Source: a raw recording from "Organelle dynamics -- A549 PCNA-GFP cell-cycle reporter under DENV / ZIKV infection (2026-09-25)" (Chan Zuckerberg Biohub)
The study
Live A549 human lung adenocarcinoma cells, endogenously tagged with PCNA-GFP, were left uninfected or infected with Dengue or Zika virus at MOI 5 (70,000 cells seeded per well) and imaged in 3D on the mantis correlative label-free and light-sheet microscope. The archive also holds virtual stains and tracked nuclei, not shown here.

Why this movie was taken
It is one of 33 uninfected control fields, all from well C2, for comparison with Dengue (C3) and Zika (C4) wells. It was not chosen for what it shows and may be uneventful. Left panel: fluorescence, white = PCNA, a reporter of DNA replication foci in S phase. Right panel: label-free phase of the same field, one plane. 91 frames, 30 min apart, from 3 h to 48 h after the other wells were infected; 0.227 µm per pixel. Fluorescence is a projection that may not span the cells' whole depth, reduced in size, with gamma 0.55 and fixed contrast; the brightest parts can saturate. Bleaching, drift and focus are uncorrected. Fields of one well can overlap, so they are not independent replicates.

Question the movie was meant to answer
Without infection, how do the PCNA signal and the cells' number, shape and position behave over these 45 h?

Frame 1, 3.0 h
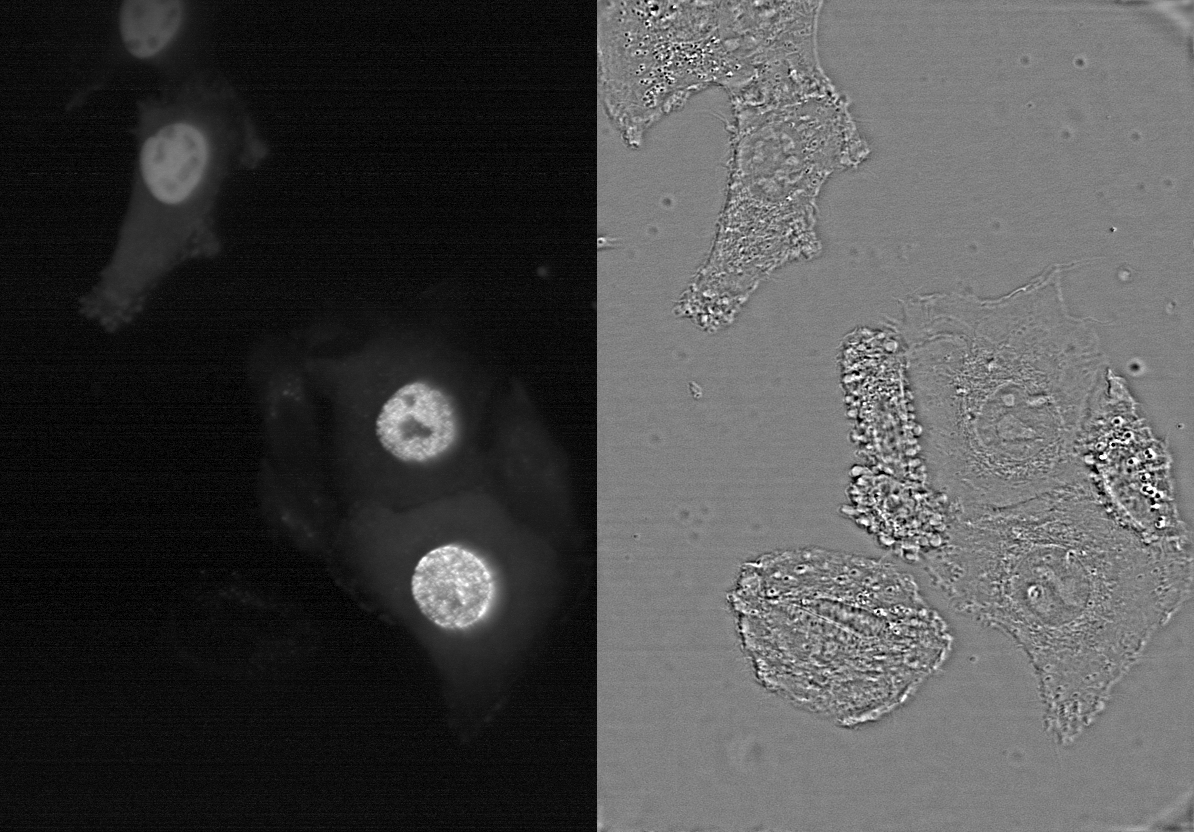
These are A549 lung carcinoma cells, adherent and migratory epithelial cells that normally keep cycling when sparsely plated. PCNA is the ring-shaped clamp that encircles DNA and holds polymerases at replication forks. In other work, tagged PCNA is diffuse in the nucleus in G1 and G2, gathers into many fine foci in early S, shifts toward the nuclear and nucleolar edges in mid S, and forms fewer, larger foci in late S. At mitosis it disperses through the rounded cell. Without virus, this field asks how replication, division, shape and movement proceed on their own.

The cells are out of step. Two neighbouring, thinly spread cells are replicating DNA: both nuclei are packed with PCNA foci. One has fine foci and dark nucleoli, suggesting early S; the other has extra signal along its rim and less distinct nucleoli, so it is probably nearer mid S. The two cells at the upper left hold smooth nuclear PCNA with dark nucleoli, which fits G1 or G2; one frame cannot separate these.

Three or so rough-textured cells around the S-phase pair, including a blebbed, elongated one and a vacuole-filled one, show almost no nuclear PCNA. They may be dying or dead, quiescent, or poorly expressing the tag; persistent immobility would favour death.

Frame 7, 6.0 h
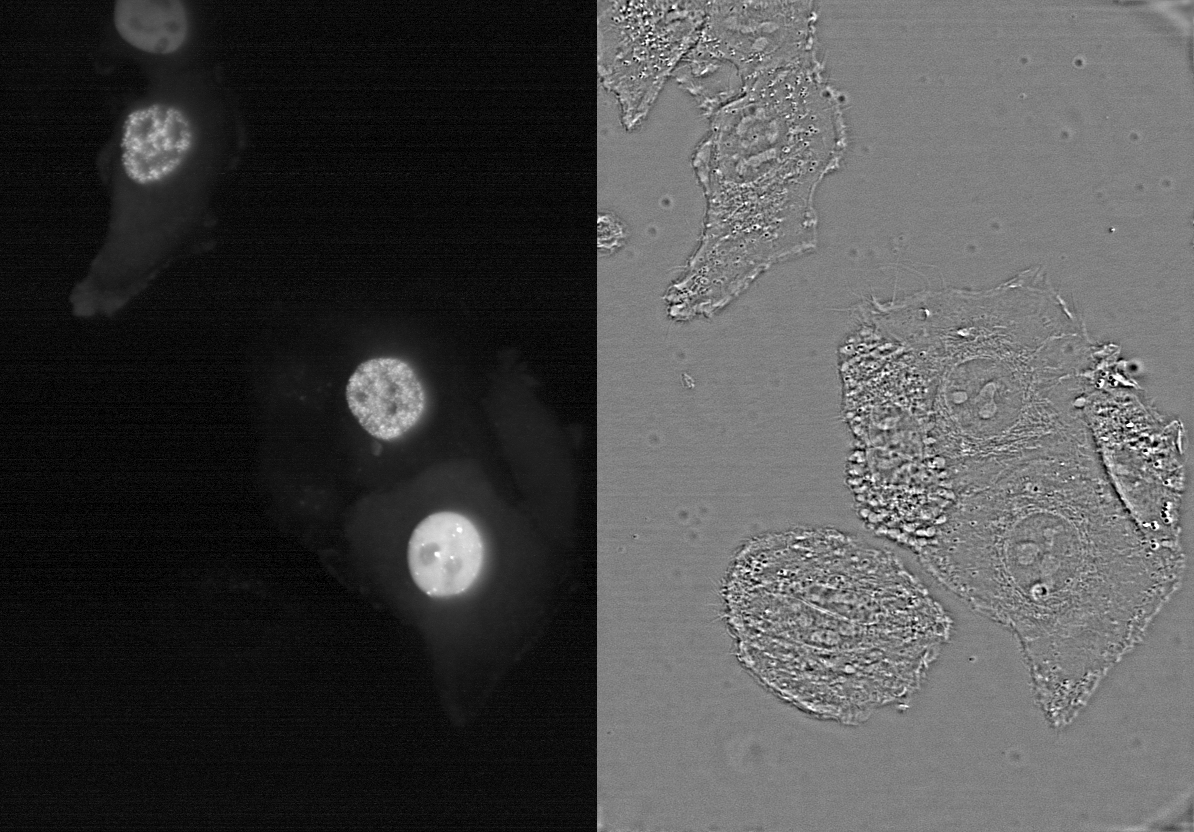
The replication programme moves forward in three cells, each on its own schedule. The lower cell of the central pair finishes most of its S phase: its PCNA gathers into fewer, larger foci from about 4 to 5.5 h, as expected for late-replicating heterochromatin. By 6.0 h the PCNA is almost smooth with only a few bright spots, so most clamps have probably been unloaded within 30 min as the cell nears or enters G2. Its neighbour keeps dense, fine foci throughout and is still earlier in S.

The upper-left cell holds diffuse PCNA until 4.5 h, then forms foci by 5.0 h that sharpen by 6.0 h. This fits S-phase entry and makes its earlier state G1; repair foci are less likely. The cell above it stays diffuse.

None of the well-tagged cells divides, but a PCNA-poor cell at the upper margin rounds up on a fan of retraction fibres at 4.0 h and is flat again at 4.5 h. This is probably mitosis, though most of the cell lies outside the field. The elongated, PCNA-poor cell has broadened, and the vacuole-filled one has changed shape, so death now looks less likely for both. Low tag expression or quiescence remains possible.

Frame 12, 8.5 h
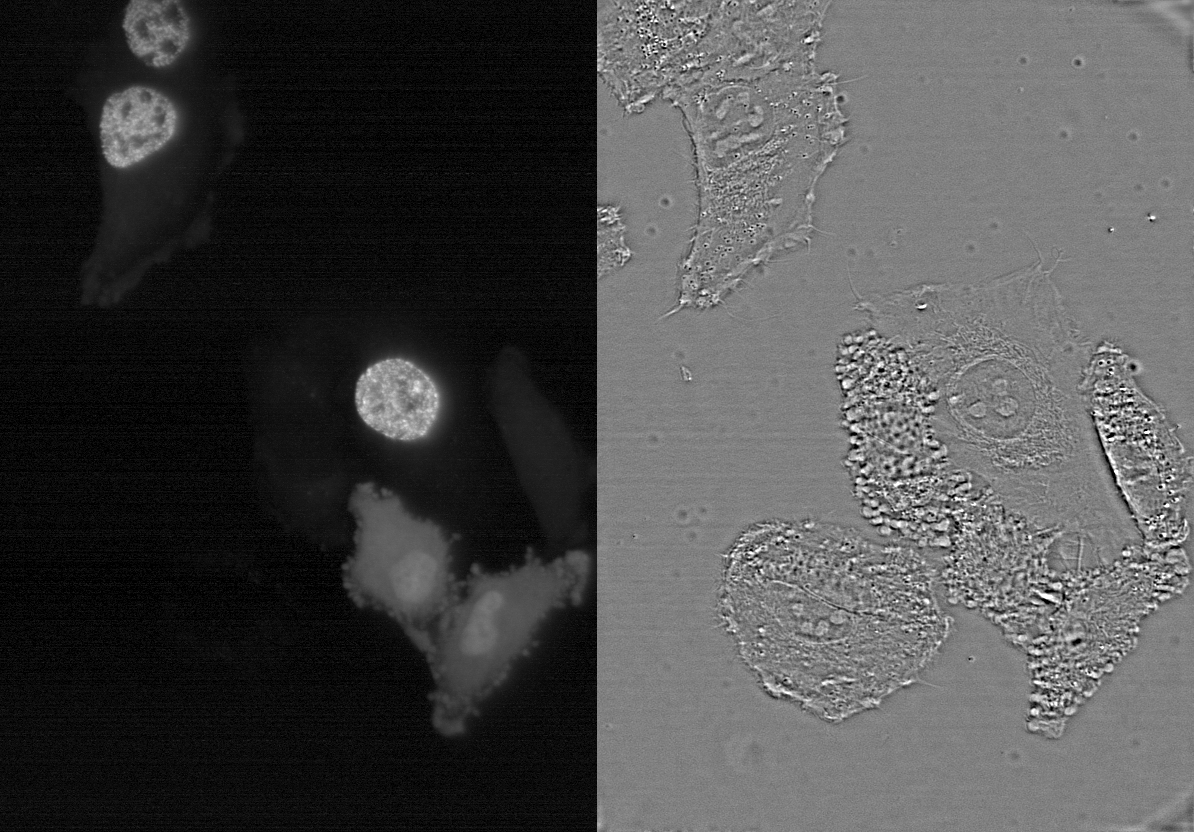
The lower cell of the central pair completes G2 and divides, confirming that its loss of foci marked the end of S phase. Its PCNA stays smooth from 6.5 to 7.5 h, so G2 lasts only about 1.5 to 2 h. By 7.5 h its nucleoli are fading, probably in prophase. By 8.0 h the cell has rounded, leaving retraction fibres attached to the substrate, and PCNA fills the cell because the nuclear envelope has opened. By 8.5 h two daughters are respreading, largely within the mother's footprint and probably guided by those adhesions. Their small nuclei are only modestly brighter than the cytoplasm, consistent with rebuilt envelopes and PCNA import still under way.

The uppermost cell forms PCNA foci by about 7.0 h, so it too was in G1 and has entered S. The cell below it and the divided cell's former neighbour keep replicating. The live daughters share the blebbed, rough texture of the PCNA-poor cells, making that texture weak evidence of death.

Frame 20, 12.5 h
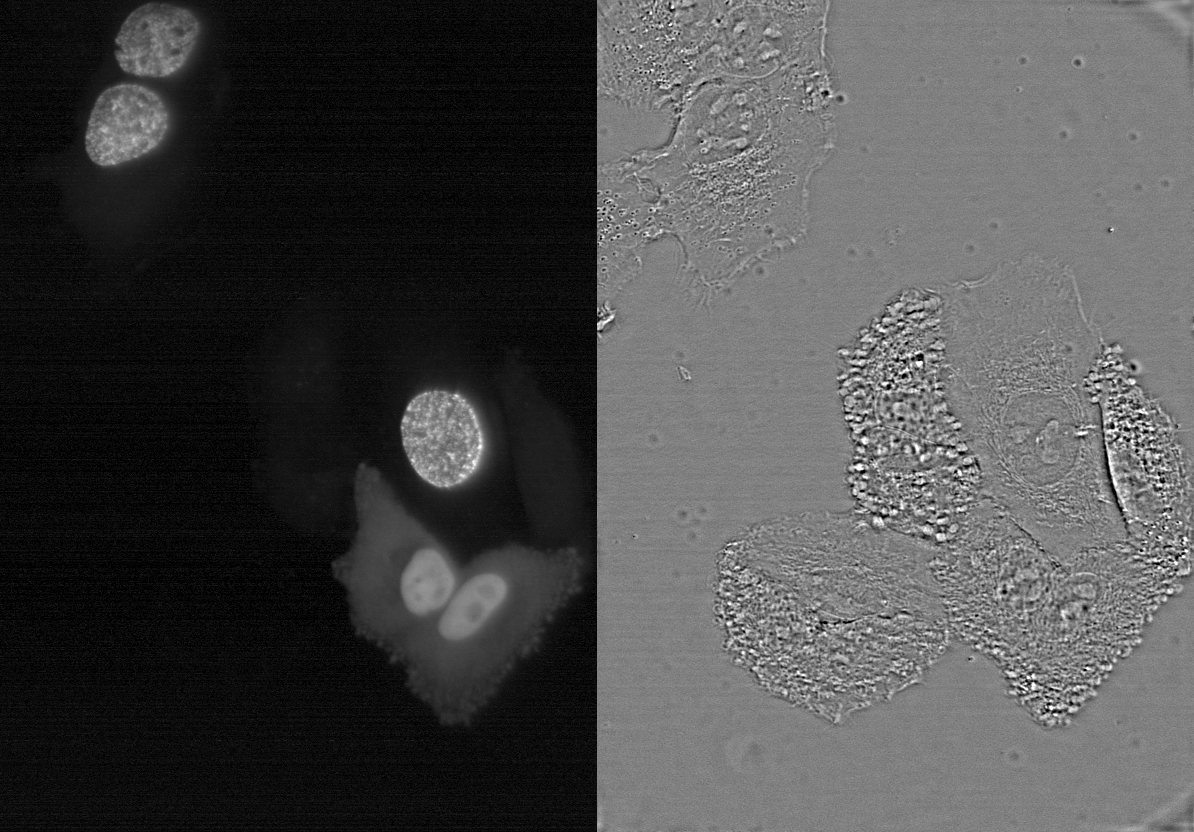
The daughters have settled into G1. By 9.0 h they have respread against each other, and their small nuclei gain PCNA and regain dark nucleoli as import and nucleolar rebuilding proceed. Their nuclear PCNA stays smooth through 12.5 h, about 4 h after division, so neither shows S-phase entry.

One of two apposed PCNA-poor cells, left of the daughters, rounds up at 11.0 h on radiating retraction fibres while its partner stays flat. It has respread by 11.5 h, with a blebbed surface like that of the earlier daughters. This is probably mitosis, although two daughters are not resolved and a transient contraction remains possible. If so, low tag expression explains this cell's dark nucleus better than quiescence or death.

The three replicating cells remain in S phase. In the mother's former neighbour, more PCNA lines the nuclear rim, suggesting mid S; its S phase has now lasted at least 9.5 h. A cell entering from the left spreads into contact with the lower cell of the upper pair, whose long tail shortens.

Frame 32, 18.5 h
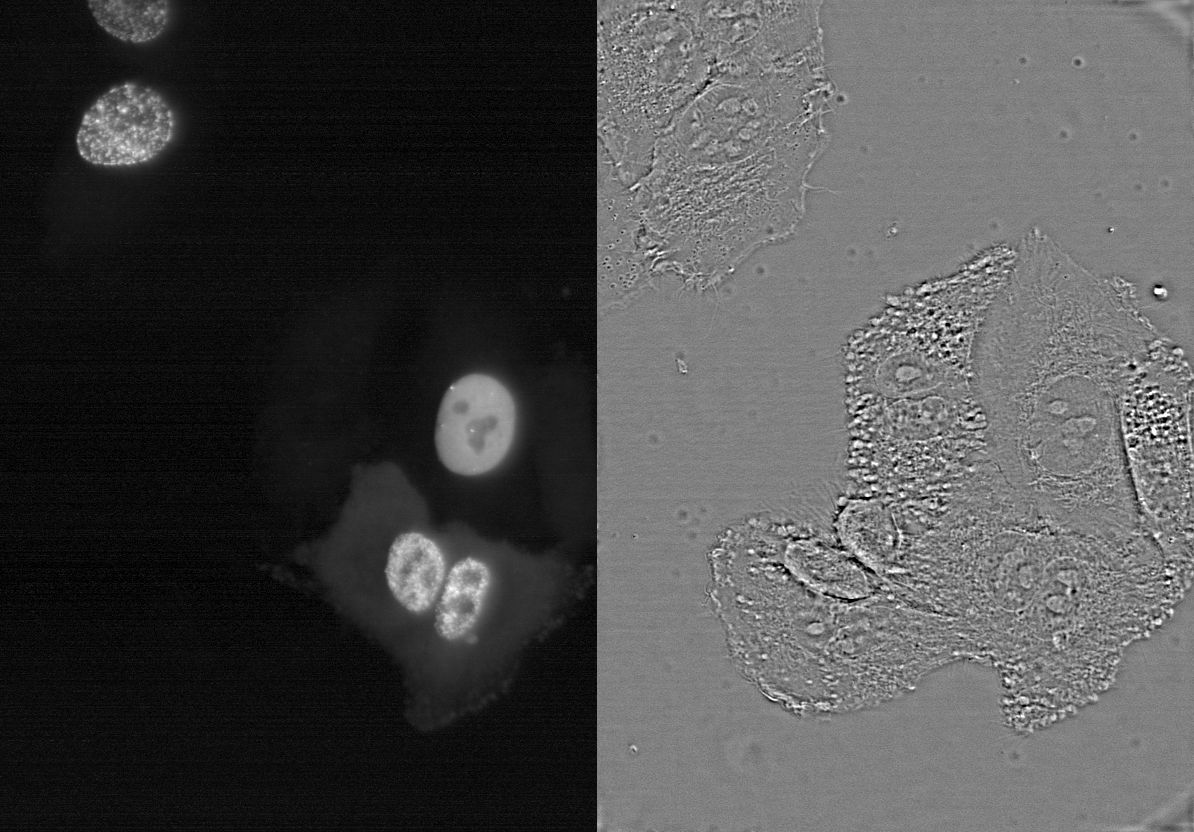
The replicating cell beside the daughters finishes S phase. Its PCNA coarsens from about 14.5 h into large clusters by 17.5 h, as late heterochromatin replicates, then is nearly smooth around dark nucleoli at 18.0 h, with only scattered last spots. Most clamps have been unloaded within 30 min, and the cell is in or entering G2. Its S phase lasted at least 14.5 h.

The sister cells enter S separately: the left gains foci between 15.5 and 16.0 h, the right between 17.5 and 18.0 h. After dividing together, they therefore spent roughly 7 to 8 and 9 to 10 h in G1, so the sisters commit to S independently, probably through small differences in CDK activity or inherited regulators.

The upper pair still replicates; larger foci in the lower cell suggest progress toward late S, about 13.5 h after entry.

PCNA-poor cells keep cycling too. The upper cell of the lower-left group rounds on retraction fibres at 18.0 h and is two lens-shaped daughters at 18.5 h. Its partner, which rounded at 11.0 h, now appears to hold two nuclei, favouring mitosis then. The blebbed, PCNA-poor column above them is a pair of cells: a sharp border crosses it at 13.0 h, when the lower one briefly loses its blebs, and neither has rounded since 3.0 h.

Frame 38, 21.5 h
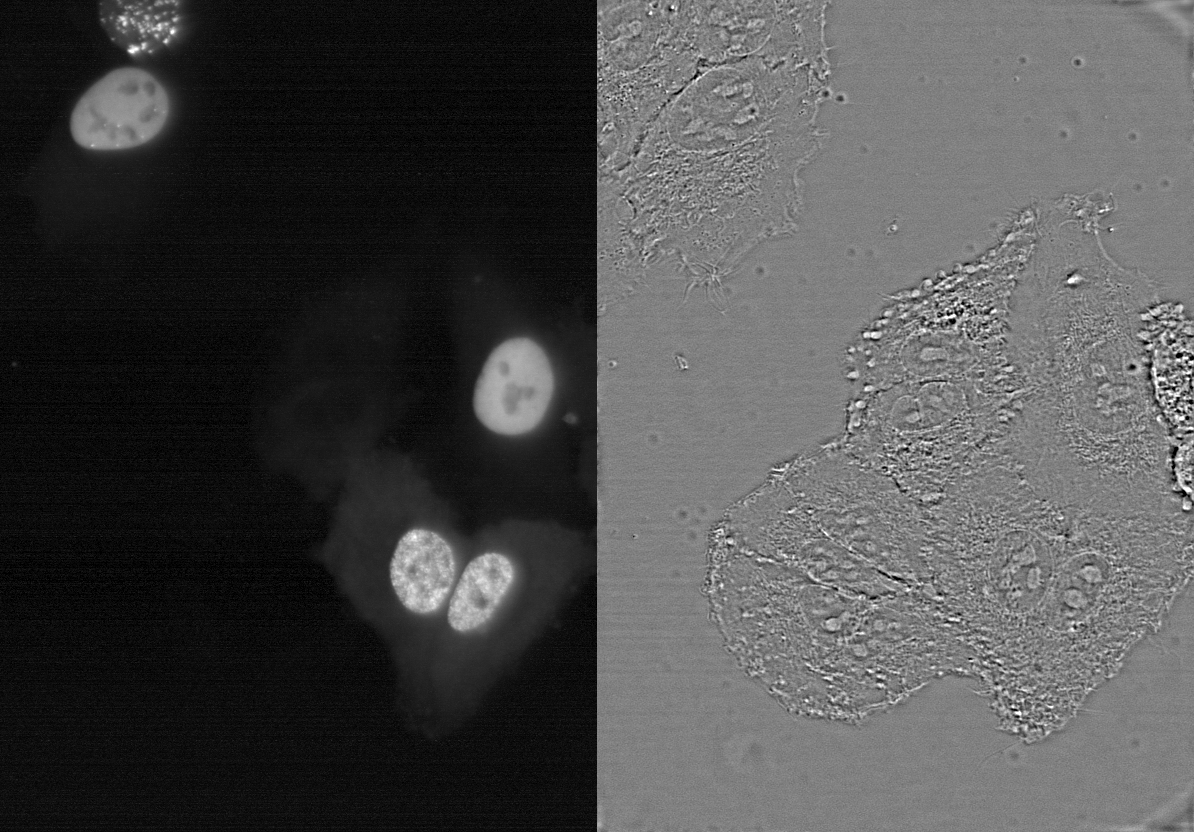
The lower cell of the upper pair completes nearly all of its S phase. Its PCNA stays in coarse foci through 20.0 h, then turns almost smooth around dark nucleoli by 20.5 h as most clamps are unloaded. A handful of tiny foci remain near the rim and nucleoli at 21.5 h, possibly the last forks or repair sites. Having entered S by about 5 h, it spent roughly 15 to 16 h replicating. The uppermost cell now has sparse, large foci, consistent with late S, about 14.5 h after entry. The sisters keep replicating, while the cell beside them has stayed smooth for about 3.5 h, already a longer G2 than the first dividing cell's.

The vacuole-rich cell at the right rounds up by 20.0 h and forms two lobes by 20.5 h, probably cytokinesis; if so, its dark nucleus reflects low tag expression rather than arrest.

The new lower-left daughters spread flat by 19.0 h beside the older cells of their group. The border between the two blebbed cells above shows again at 19.5 h, when the lower one loses its blebs, and blebs return by 20.5 h, so blebbing here switches on and off within an hour.

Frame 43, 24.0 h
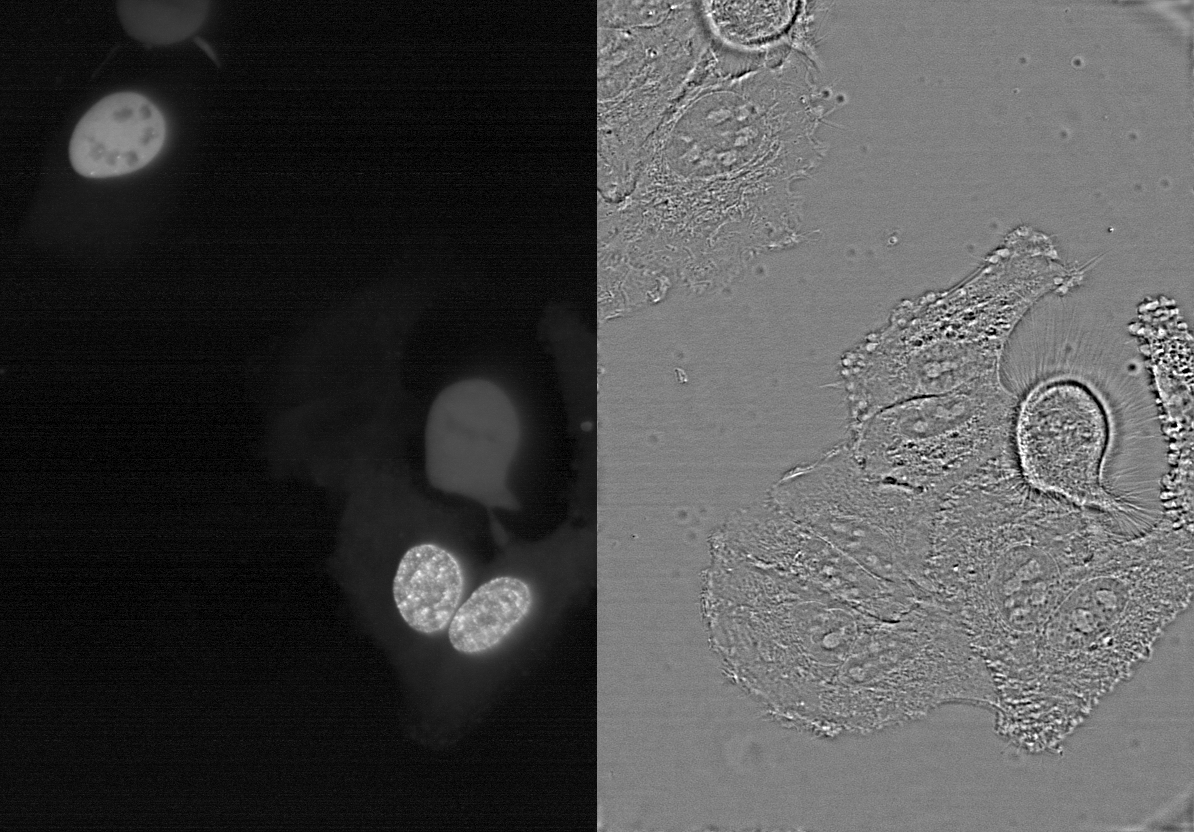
Two cells that finished replication now enter mitosis, after very different G2 lengths. The former neighbour of the first mother keeps smooth nuclear PCNA through 23.5 h, so its G2 lasted about 6 h, against 1.5 to 2 h in the first divider. By 24.0 h it has rounded up and drawn in its spread margins, leaving a fan of retraction fibres. Its PCNA is diluted through the cell because the envelope has opened, and a faint dark band across the middle is probably a metaphase plate that excludes PCNA.

The uppermost cell loses its late-S foci by 22.0 h, ending roughly 15 h of replication. It too is round by 24.0 h with dispersed PCNA, so its G2 was only about 2 h. It overtook the cell below, which is still in G2 after 3.5 h and keeps its few tiny foci. The two had S phases of similar length, so in this pair the length of S does not set the length of G2.

The sisters keep replicating; the left one's foci coarsen and line its rim, suggesting mid S. The blebbed cells remain a pair with a border between them.

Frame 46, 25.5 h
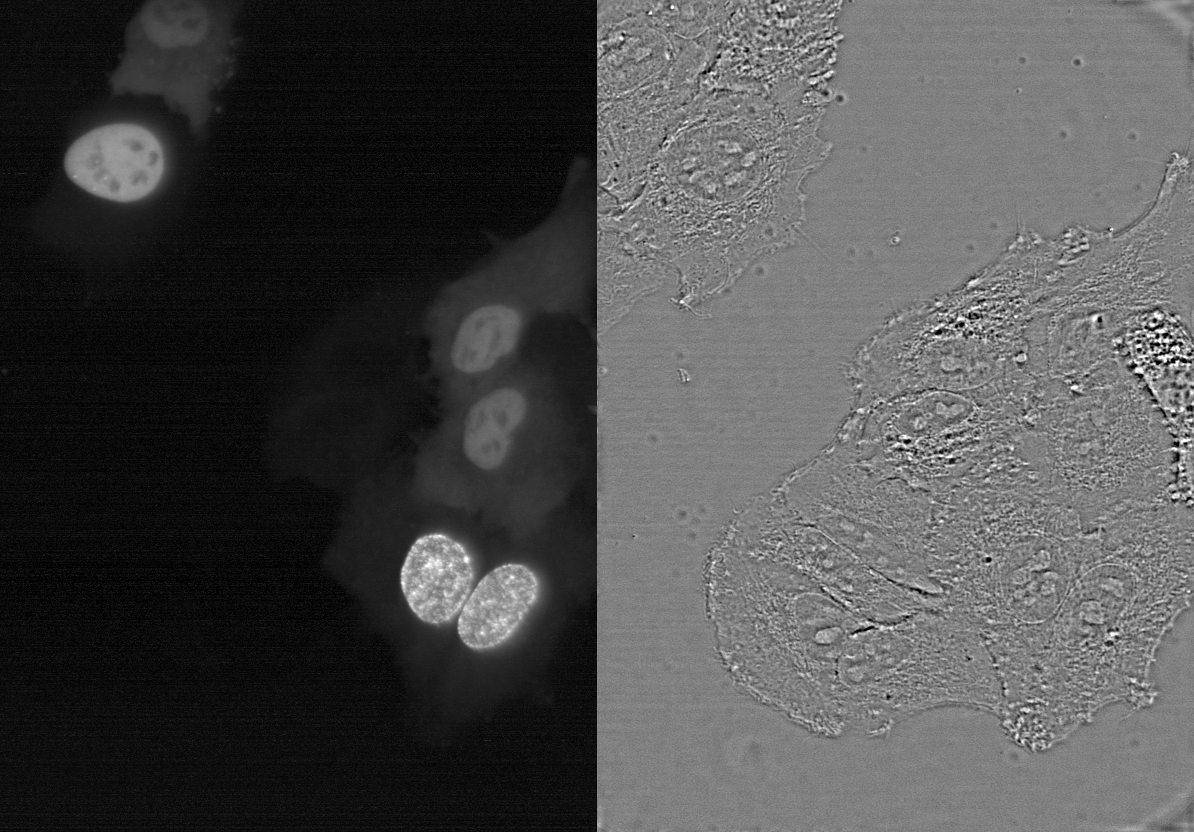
The mother's former neighbour completes mitosis, and its daughters return to interphase within about an hour. By 24.5 h two cells lie on either side of the former dark band, supporting its reading as a metaphase plate that set the cleavage axis. Their outer margins bleb, probably where cortical tension and internal pressure are released unevenly as they respread. PCNA fills both cells at 24.5 h; by 25.0 h it is concentrated in small nuclei with dark nucleolar regions, so the envelopes have resealed and import has resumed. By 25.5 h both daughters are flat, and the upper one extends a long process into open space, already exploring beyond its mother's footprint.

The uppermost cell follows the same course, but only one reformed nucleus is visible; its sister probably lies outside the field. The cell below stays nearly smooth with its tiny foci, so its G2 now equals or exceeds 5 h. The earlier sisters keep replicating, with rim foci now also evident in the right one, suggesting mid S.

